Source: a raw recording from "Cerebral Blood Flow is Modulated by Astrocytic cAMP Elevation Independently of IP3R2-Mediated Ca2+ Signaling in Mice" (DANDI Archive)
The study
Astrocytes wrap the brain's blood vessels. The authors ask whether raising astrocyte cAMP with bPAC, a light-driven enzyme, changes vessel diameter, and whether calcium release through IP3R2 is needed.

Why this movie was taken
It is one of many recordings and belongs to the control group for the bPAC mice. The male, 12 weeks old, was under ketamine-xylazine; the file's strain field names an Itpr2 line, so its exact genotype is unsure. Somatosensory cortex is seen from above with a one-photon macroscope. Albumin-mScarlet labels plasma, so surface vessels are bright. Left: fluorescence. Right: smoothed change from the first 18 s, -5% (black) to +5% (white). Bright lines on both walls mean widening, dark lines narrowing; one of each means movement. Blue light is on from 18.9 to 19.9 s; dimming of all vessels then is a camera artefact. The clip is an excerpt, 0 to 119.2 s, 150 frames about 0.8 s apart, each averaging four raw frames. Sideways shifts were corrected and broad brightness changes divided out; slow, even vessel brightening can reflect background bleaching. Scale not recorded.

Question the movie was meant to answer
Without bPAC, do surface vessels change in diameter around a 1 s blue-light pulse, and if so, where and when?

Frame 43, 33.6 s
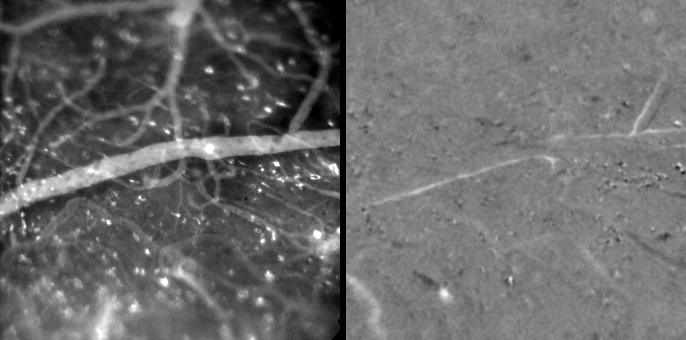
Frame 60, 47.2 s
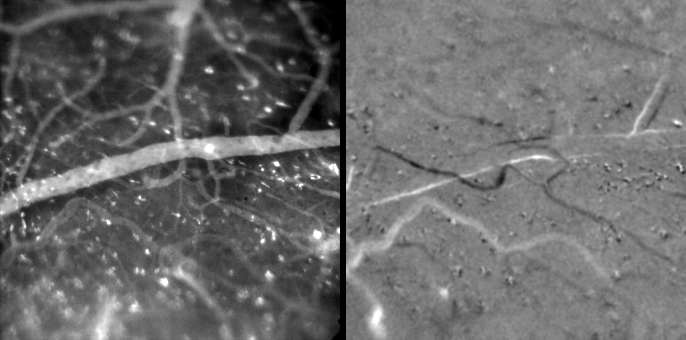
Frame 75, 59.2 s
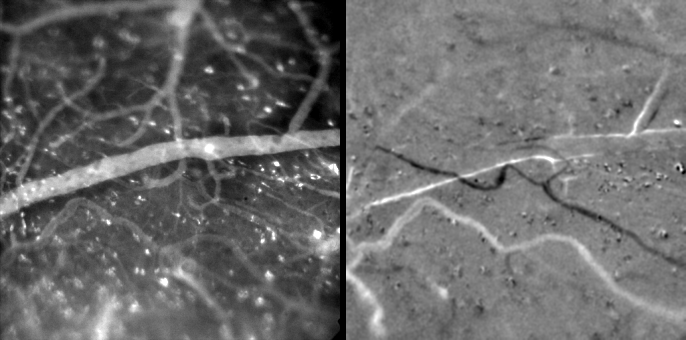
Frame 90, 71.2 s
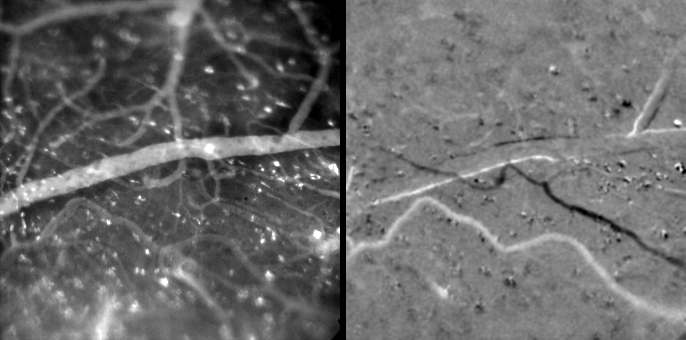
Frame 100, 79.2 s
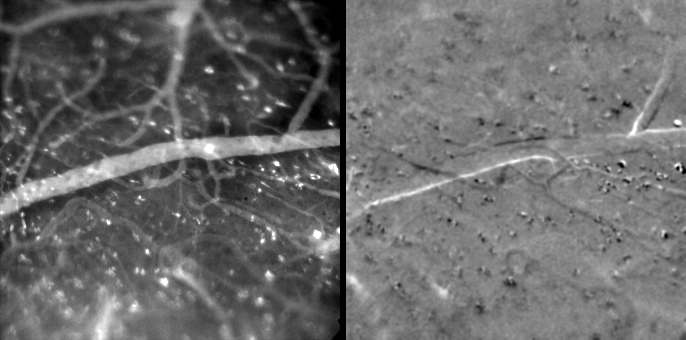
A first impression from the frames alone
A lasting bright spot appears as the dark slug leaves: possible release of a stalled red-cell plug. Seen: the spot is absent at 23.2 and 26.4 s, a faint haze at 27.2 s and clear at 30.4 s, with a short dark slug just beside it. By 36.8 s the slug has moved away and a bright tail points from the spot toward it. By 40.8 s the slug is near the field edge. The spot stays in place to 119.2 s, varying in strength and weaker late. The notes describe the slug but not the spot. Inference: a plug of red cells or a leukocyte may have held the baseline signal low there, probably where a vessel rises to the surface. When it moved off, plasma filled the site, so signal rose there and a dark packet travelled slowly away. Known: small cerebral vessels can stall and reopen spontaneously. Onset about 8 s after the light ended may be chance. A leak or a cell moving into focus would give a spot but would not by itself explain the slug.

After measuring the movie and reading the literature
A near-stalled brain capillary restarts spontaneously or after light
In one small vessel of one anaesthetised mouse, blood that was barely moving cleared a dark packet, probably rich in red cells, refilled with bright plasma and then flowed much faster; one light pulse cannot show whether the light mattered.

What could not be tested comes first: what the dark cells are, where the vessel was hindered, and whether light mattered. One vessel in 1 of 6 movies shows the full sequence.

The bright spot is real. It sits at the upper end of a blurred vessel and is the most lasting local brightening in the movie, while the ring around it stays flat. The image does not drift and sharpness shows no step.

A kymograph along the slug's path shows light and dark bands creeping away from the spot from the first frame, before the light, at about 0.15-0.5 px per frame. The direction agrees in 15 of 15 overlapping windows to frame 33; several clearly beat a shuffled null, but those around frames 15-29 hardly do. Tracks to either side correlate less. From about 22-24 s bright signal grows at the spot end. The dark/bright boundary stands near 34 px until 33.6 s, then runs off at about 5 px per frame. Later streaks cross the same track at about 17 px per frame, and fluctuations at the spot reappear downstream with growing delay. The spot thus lies in line with flowing blood. That fast speed may be aliased by 0.8 s sampling.

The best reading is a nearly stalled capillary that restarts, with plasma replacing red-cell-rich blood. Red cells are inferred from the plasma label. The reader's plug is only partly supported. Bands creeping beyond the spot speak against a plug there, but the still boundary just before release is what a held obstruction would give, and creep could not be measured then. A leak is unlikely but not excluded: its peak falls and it spreads mainly along the vessel, yet its total does not fall.

The vessel may have slowed again around 61-73 s, when coherence fell and a dark cluster crept before leaving; this was not tested against a null. Light remains untested as a cause with one pulse, though the creep came before it.

Of five other movies, none repeats the sequence; one has a loop mostly dark for about 26 s that clears. Only selected vessels were traced. The baseline window and the excerpt set how lasting the spot seems.

The record does not mention this; the paper was not found. Spontaneous stalls and recovery in plasma-labelled cortex are known, nearest PMC10495839, and repeat stalls are reviewed. What is left as new is a single view of creep before restart.

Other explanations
1. Leak or microbleed at the spot (about 6%). For: lasting, broad, and its fitted integral does not fall (3034 at frames 43-45, 3162 at 136-150) while its centre shifts about 5 px. Against: cross-vessel sigma 3.5-3.7 px to frame 130 (4.4 at the end), growth mainly along the vessel (5.2 to 7.7 px), falling peak, fluctuations that travel downstream. Not excluded.
2. Focus, movement or processing artefact (about 2%). For: bright points shift after the light. Against: no drift or focus step, flat ring, directed motion.
3. Ordinary change in cell/plasma mix without a stall (about 12%). For: slugs of both signs are common, and the mid-window creep is near its null. Against: creep precedes the event and measured speed rises about 35- to 100-fold, though the fast figure may be aliased.
4. Light as trigger of the restart: cannot tell with one pulse. For: spot rises 2-4 s after light-off; the 157 spell begins about 11 s after. Against: creep precedes light; a second slowing came at about 61-73 s without light; the two movies change in opposite directions.

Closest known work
Nearest opened: PMC10495839 (passages): Bessel two-photon imaging of plasma-labelled mouse cortex; 13% of capillaries stalled at some time (4-8 months), most stalls <8 s. Same: spontaneous stall and recovery. Differs: two-photon, stall statistics; in the passages read, no creeping column or slug.
PMC13334891 (review, passages): stalls often brief and self-resolving; summarises Erdener 2019 (about 15 s mean, up to a minute, more under isoflurane, repeat stalls) and Kleinfeld 1998 (irregular red-cell flow with stalling). Same: duration, recurrence. Differs: methods.
PMC12340613 (passages): oxygen falls in a stall and recovers on restart. Differs: oxygen readout.
PMC8962364 (passages): stalls and re-stalls by OCT under isoflurane after pericyte loss. Differs: disease model.
PMC5919759, PMC9204343 (abstracts only): longer obstructions and recanalisation. PMC6501506 (Erdener) was not in the open collection.
Left as new: only the view of slow creep before one restart, in a one-photon plasma-label recording.

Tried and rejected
Drift and focus loss as causes. Bleaching or background: ring flat. Off-path kymographs at +/-7 and +/-9 px showed no comparable creep, although -7 px caught the edges of the broad spot and slug. Boundary by steepest step was unstable; zero crossing was used, and it too fails after frame 53 (67.5, 53, 70 px at frames 54-56). My earlier draft rejected a plug at the spot; the still boundary in frames 34-43 does not allow that. Search for other lasting bright sites in all six movies: one vessel segment in rec_16130157, no slug identified.
Could the processing make it? Averaging four frames and 0.8 s sampling can alias the fast speed, and could in principle alias regular bands into slow creep, though bands moving far within 0.8 s should blur. The first-18-s baseline sets the sign and apparent permanence of the spot. The excerpt omits the time before and after, so the stall's start and normal flow are unknown. Dividing out broad brightness should not make a local spot with a flat ring. Raw 5 Hz frames were not available to test these.

